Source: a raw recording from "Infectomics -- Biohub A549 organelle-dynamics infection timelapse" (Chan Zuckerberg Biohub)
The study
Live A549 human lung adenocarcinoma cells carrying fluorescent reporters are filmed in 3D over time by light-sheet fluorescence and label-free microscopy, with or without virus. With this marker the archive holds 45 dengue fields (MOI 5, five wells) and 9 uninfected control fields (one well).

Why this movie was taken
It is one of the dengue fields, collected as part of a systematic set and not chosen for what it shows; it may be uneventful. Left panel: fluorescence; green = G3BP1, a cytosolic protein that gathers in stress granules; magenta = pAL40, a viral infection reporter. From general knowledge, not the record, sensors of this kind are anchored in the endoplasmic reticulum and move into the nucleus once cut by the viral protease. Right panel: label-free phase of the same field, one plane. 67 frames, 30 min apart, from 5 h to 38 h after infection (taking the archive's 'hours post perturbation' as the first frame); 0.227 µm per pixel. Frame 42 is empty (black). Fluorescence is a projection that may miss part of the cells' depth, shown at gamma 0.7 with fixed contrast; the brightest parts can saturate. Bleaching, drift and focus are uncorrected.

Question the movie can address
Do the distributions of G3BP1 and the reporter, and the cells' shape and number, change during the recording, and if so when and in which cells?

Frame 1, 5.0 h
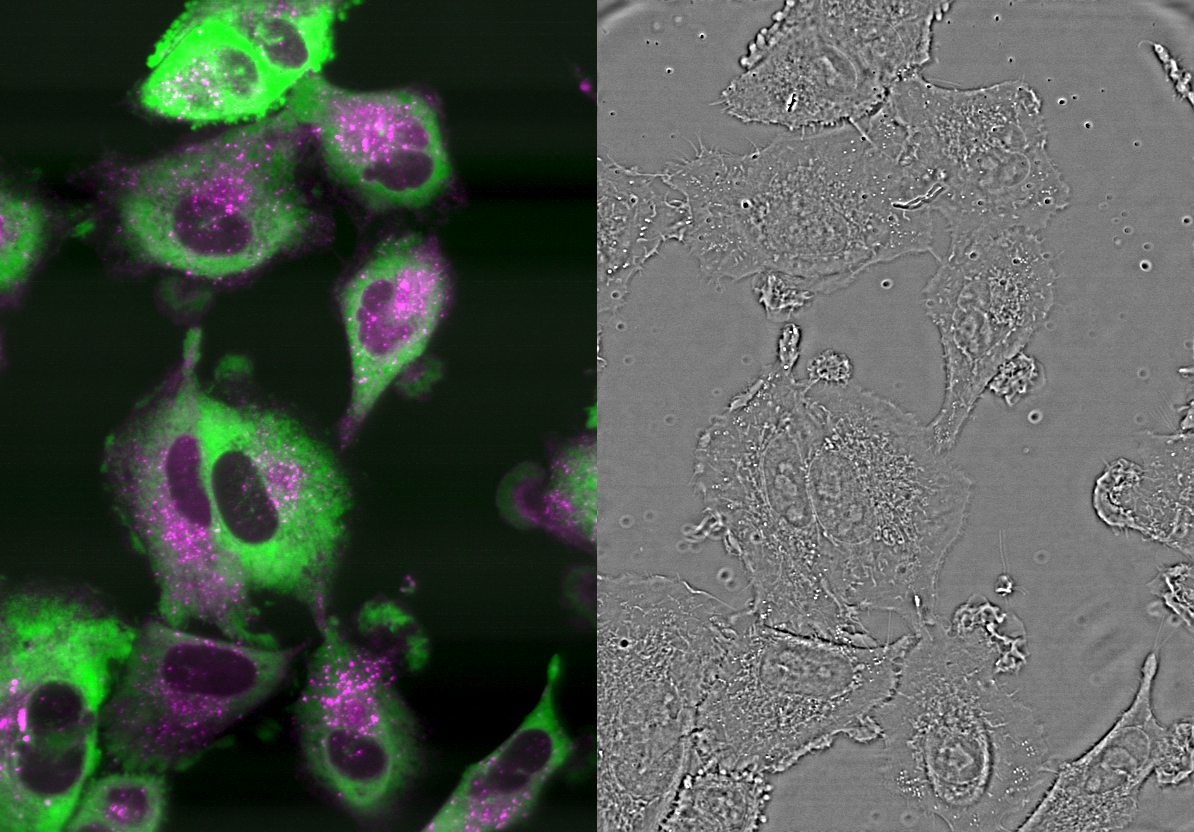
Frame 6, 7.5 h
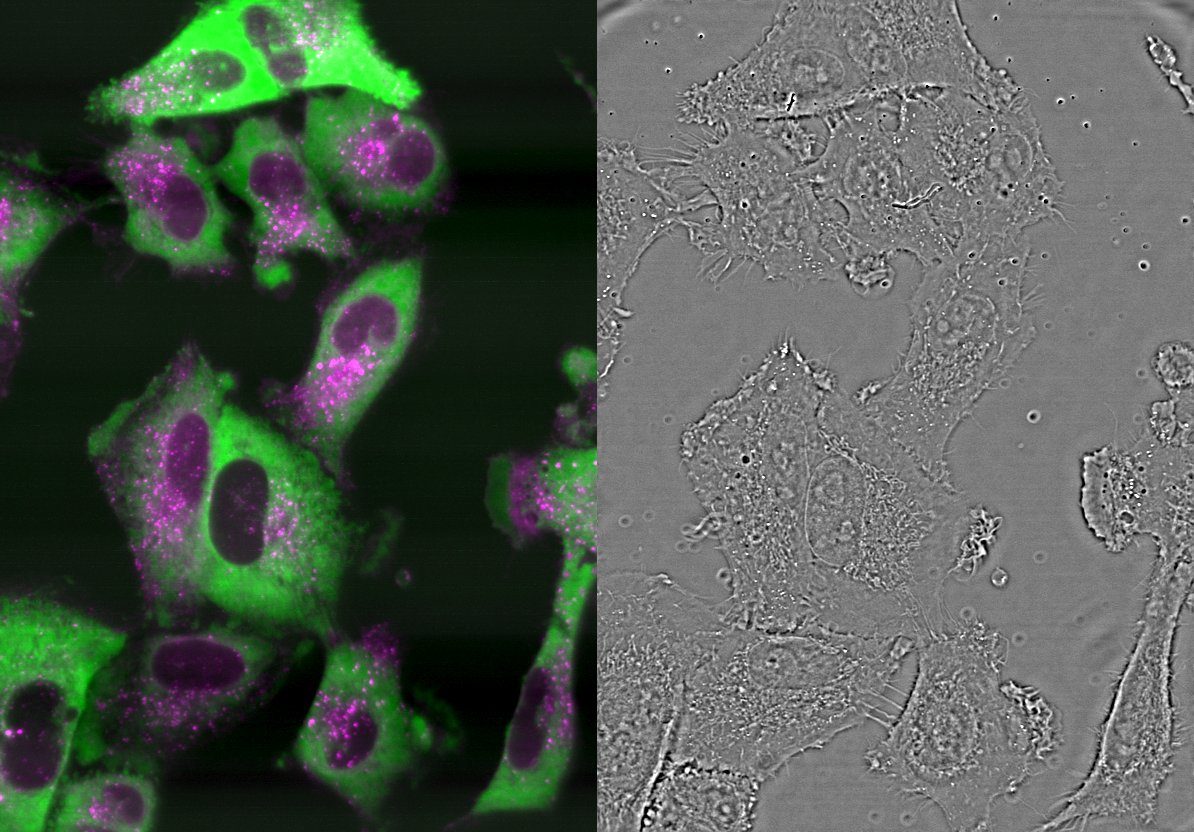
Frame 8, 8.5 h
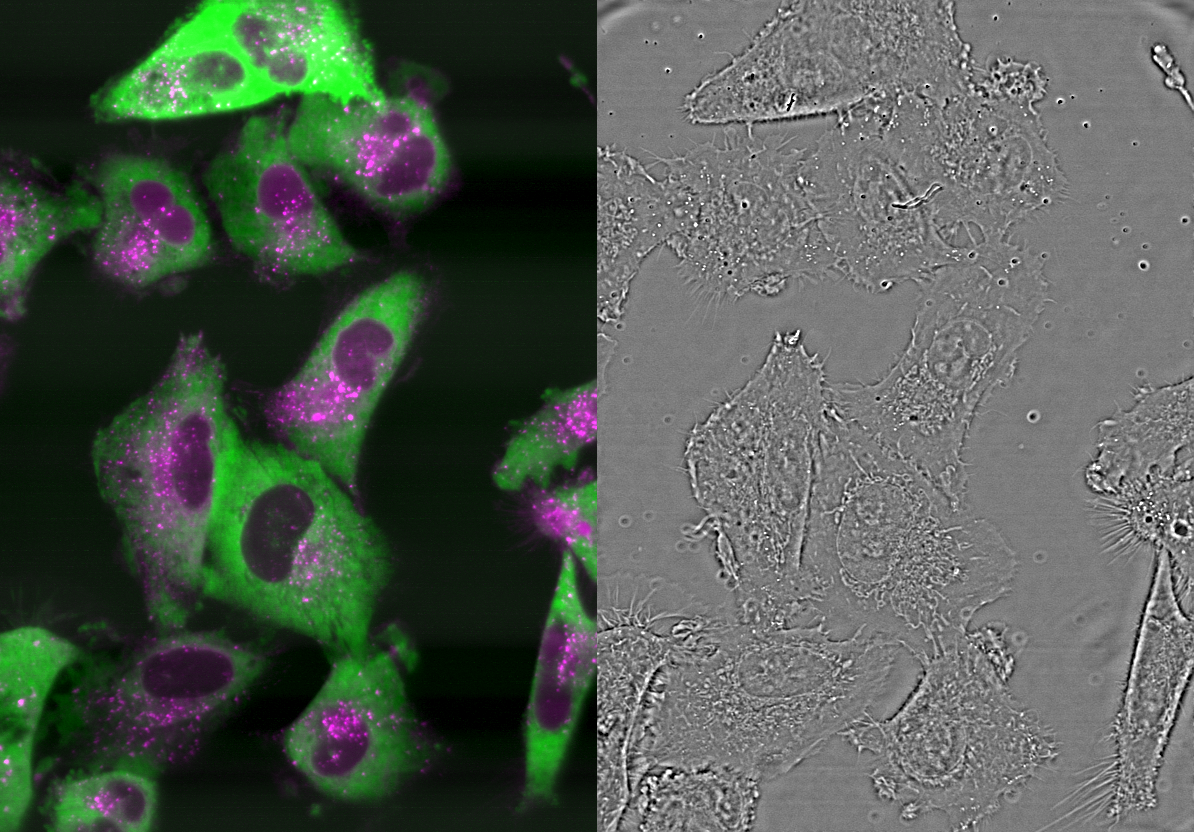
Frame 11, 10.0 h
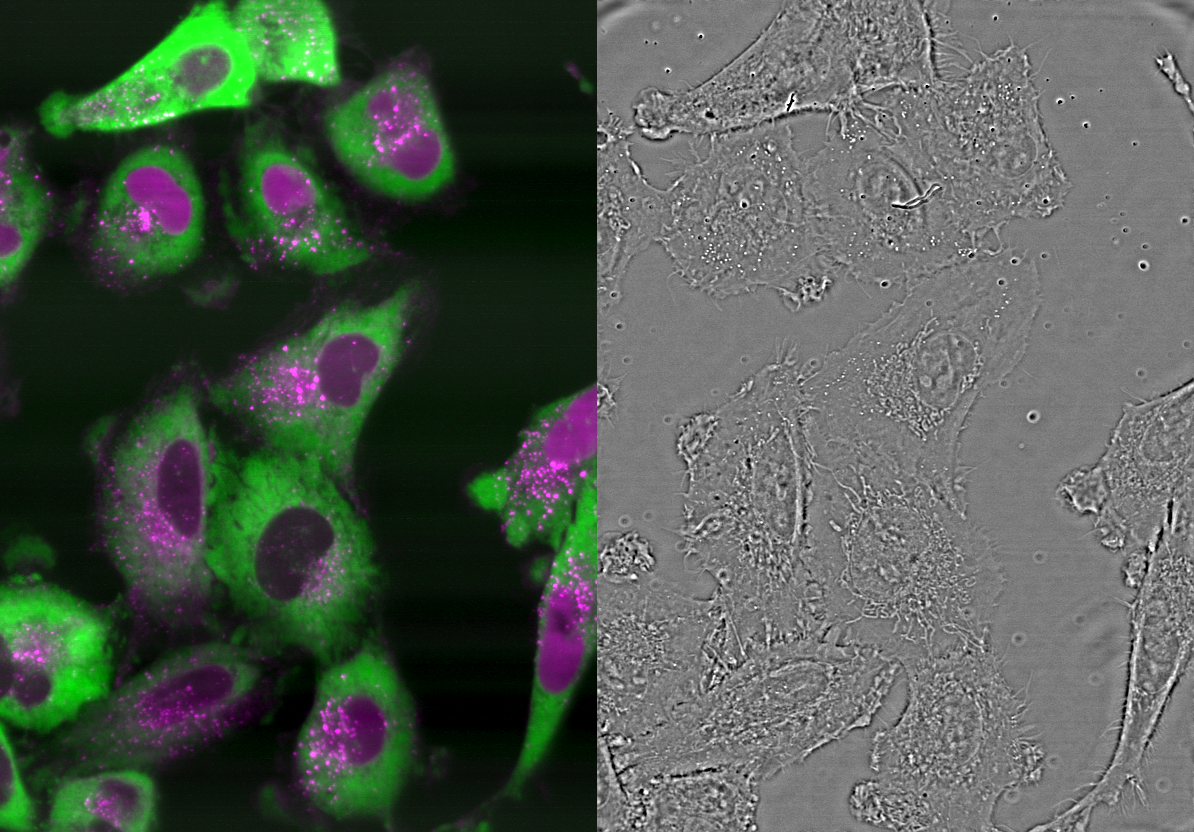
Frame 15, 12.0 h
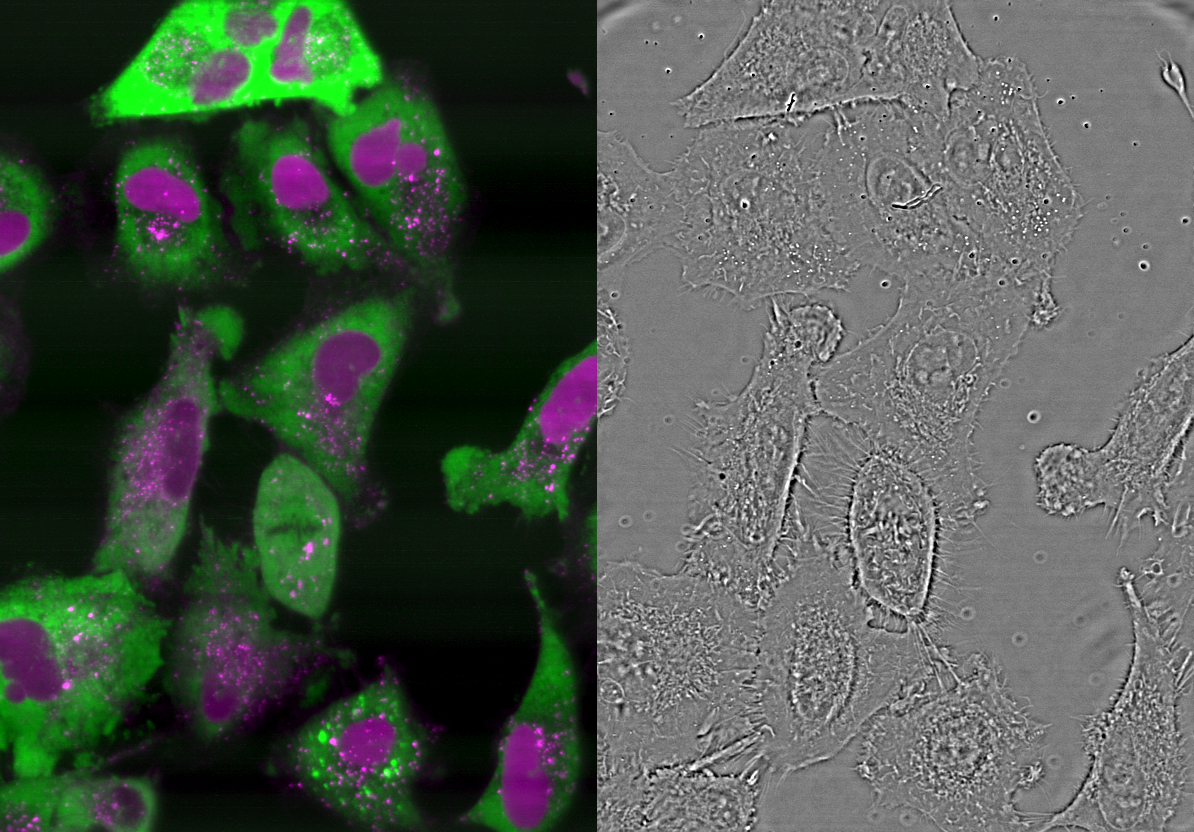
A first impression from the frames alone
Deaths concentrate in the lineages that started with the most G3BP1. Seen: most of the roughly seven probable deaths trace to these three founders. They are three of the bright upper group (from 27.5, 30.5 and 36.5-37.0 h), both daughters of the right central cell (26.5 and 32.0 h) and the large lower-left cell (36.0 h onward). The lower-right corner death has no clear ancestry. Dimmer-G3BP1 lineages mostly survive to 38 h: the pair born at 7.0 h, the daughters of the original left central cell, the daughters of the cell beneath that pair, and the daughters born at 28.5 h. The notes treat the deaths as separate routes and do not compare founder G3BP1. Inference: high G3BP1 may promote translation arrest or antiviral signalling, or may mark reporter overexpression, cell thickness or clonal differences. Numbers are small and relatives are not independent.

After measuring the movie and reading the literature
Early G3BP1 brightness: no reliable link to death
In one dengue-infected field all four founders with a recorded death were brighter in G3BP1 than the six followed founders without one, but at 15 hours brightness did not predict death of single cells in any of three other infected wells, and the same test at founder level could not settle it there.

The claim is that deaths in dengue-infected A549 cells concentrate in lineages whose founders began with the most G3BP1. The needed test, founder brightness at 5-8 h across other wells, could be run only on a few founders and is inconclusive; a substitute test at 15 h came out against the claim.

In well B3 the pattern is visible. Four of four founders with deaths are brighter (0.42-1.00) than six of six followed founders without one (0.05-0.33; exact p = 0.005, or 0.012 with the upper two as one clone). Seven deaths were seen: three in the upper group, both daughters of the right central cell, the large lower-left cell, and a lower-right cell that entered from outside. But the comparison was chosen after the fact, one upper-group cell survives, the lower-left track breaks at the image edge, and four founders leave the field, one as bright as the right central cell.

At 15 h, single-cell brightness in B3 separates dead from living cells only weakly (AUC 0.75, 5 against 8, p = 0.17). In the other wells it does not favour bright cells dying. B2 gives 0.21 or 0.09 (11 against 7), after I added two bright-cluster deaths that a phase check showed I had missed. A3 gives 0.58 (5 against 9). B1 gives 0.18 (6 against 12), rising to 0.47 if three uncertain cells are called dead. The reverse direction is therefore not secure either.

Some results go against my reading. Scored as 'any death in the lineage', B2 founders at 7 h give 0.35 to 0.83, depending on which founders are included and how the bright top pair is scored; in B1 (3 against 3 founders, 0.33) the brightest founder did have a death. Bright founders may also have more descendants in view.

The best reading, about 65%, is that a few bright clones in one field happened to die, and that counting relatives made this look strong. Similar fates among A549 sisters under a toxin are published (PMC6039982). The nearest dengue paper opened, PMC4081823, reports modest antiviral activity of G3BP1 in HuH-7 cells by bulk measures.

The projection could have shaped the ranking: thick, overlapping or saturated cells look bright. It could not create the deaths, which also appear in phase. Cause and mechanism are untested. Fates were read by one unblinded observer in four of 45 dengue fields, and no control cohort was scored. The record has no paper.

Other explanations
(a) High G3BP1 promotes death (about 10%). For: B3 founders; the adverse B2 founder scoring. Against: 15 h single-cell AUC at or below 0.58 in all three other wells.
(b) Viral load or reporter entry drives both (about 5%). For: B3 dying cells have lower nuclear reporter at 15 h (AUC 0.20, p = 0.09). Against: B2 0.74, A3 0.64, B1 0.54 (before B2 was rescored).
(c) Bright or dense clusters are protected (about 5%). For: B2 after rescoring, B1 as first scored. Against: A3 flat, B3 opposite, B1 fragile, at least two bright-cluster deaths in B2.
(d) Measurement: projection, thickness, saturation or neighbour light (about 15% that it shapes the B3 ranking materially). The green signal is a projection that may not span the cell depth, so bright may mean thick or piled up; the upper group is saturated. It cannot create the deaths, which are also seen in phase, but it could create the brightness ranking. The 60-px disc collects neighbours' light.
(e) Mitoses or exits read as deaths: grey rounded cells that later split (B3 f45-48) were excluded.

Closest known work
Nearest opened: PMC4081823 (passages opened): knockdown and overexpression showed a modest antiviral activity of G3BP1/G3BP2/CAPRIN1 against dengue-2 in HuH-7 cells. Same virus and protein; bulk virus measures, no single-cell death in the passages read. What would have been new is an expression-to-death link in single lineages; that is not supported here, so nothing new is left.
PMC6039982 (opened): A549 pedigrees under a toxin; sisters tend to die by a similar modality. Same cell line and lineage correlation; no virus or G3BP1.
PMC9640912 (passages opened): live dengue protease reporter that moves to the nucleus; no G3BP1.
Abstracts only: PMC6299096 (sister fates similar under cisplatin); PMC11234502 and PMC8824378 (G3BP1 in antiviral signalling).

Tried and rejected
Withdrawn from my first version: 'none of 11 brightest-third cells die' and 'the two brightest B2 founders have surviving progeny' as evidence, and the pooled permutation of a check, because the phase check showed missed bright deaths in B2. A B1 cell at about 13-13.5 h (f17-18) died before the 15 h cohort and is not counted. Nuclear reporter as predictor: not repeated. Automated tracks alone break at division, lobed nuclei and the f41-43 stage jump, so fates were read by eye. Reporter-negative cells were added by hand. Cells in division at f21 and the ambiguous B2 track 8 were left out or not scored. Controls: a spiky bright cell (f36-41) and a rounded pair (f54-57, probably mitosis) in one field; neither was a clear bright-cell death.

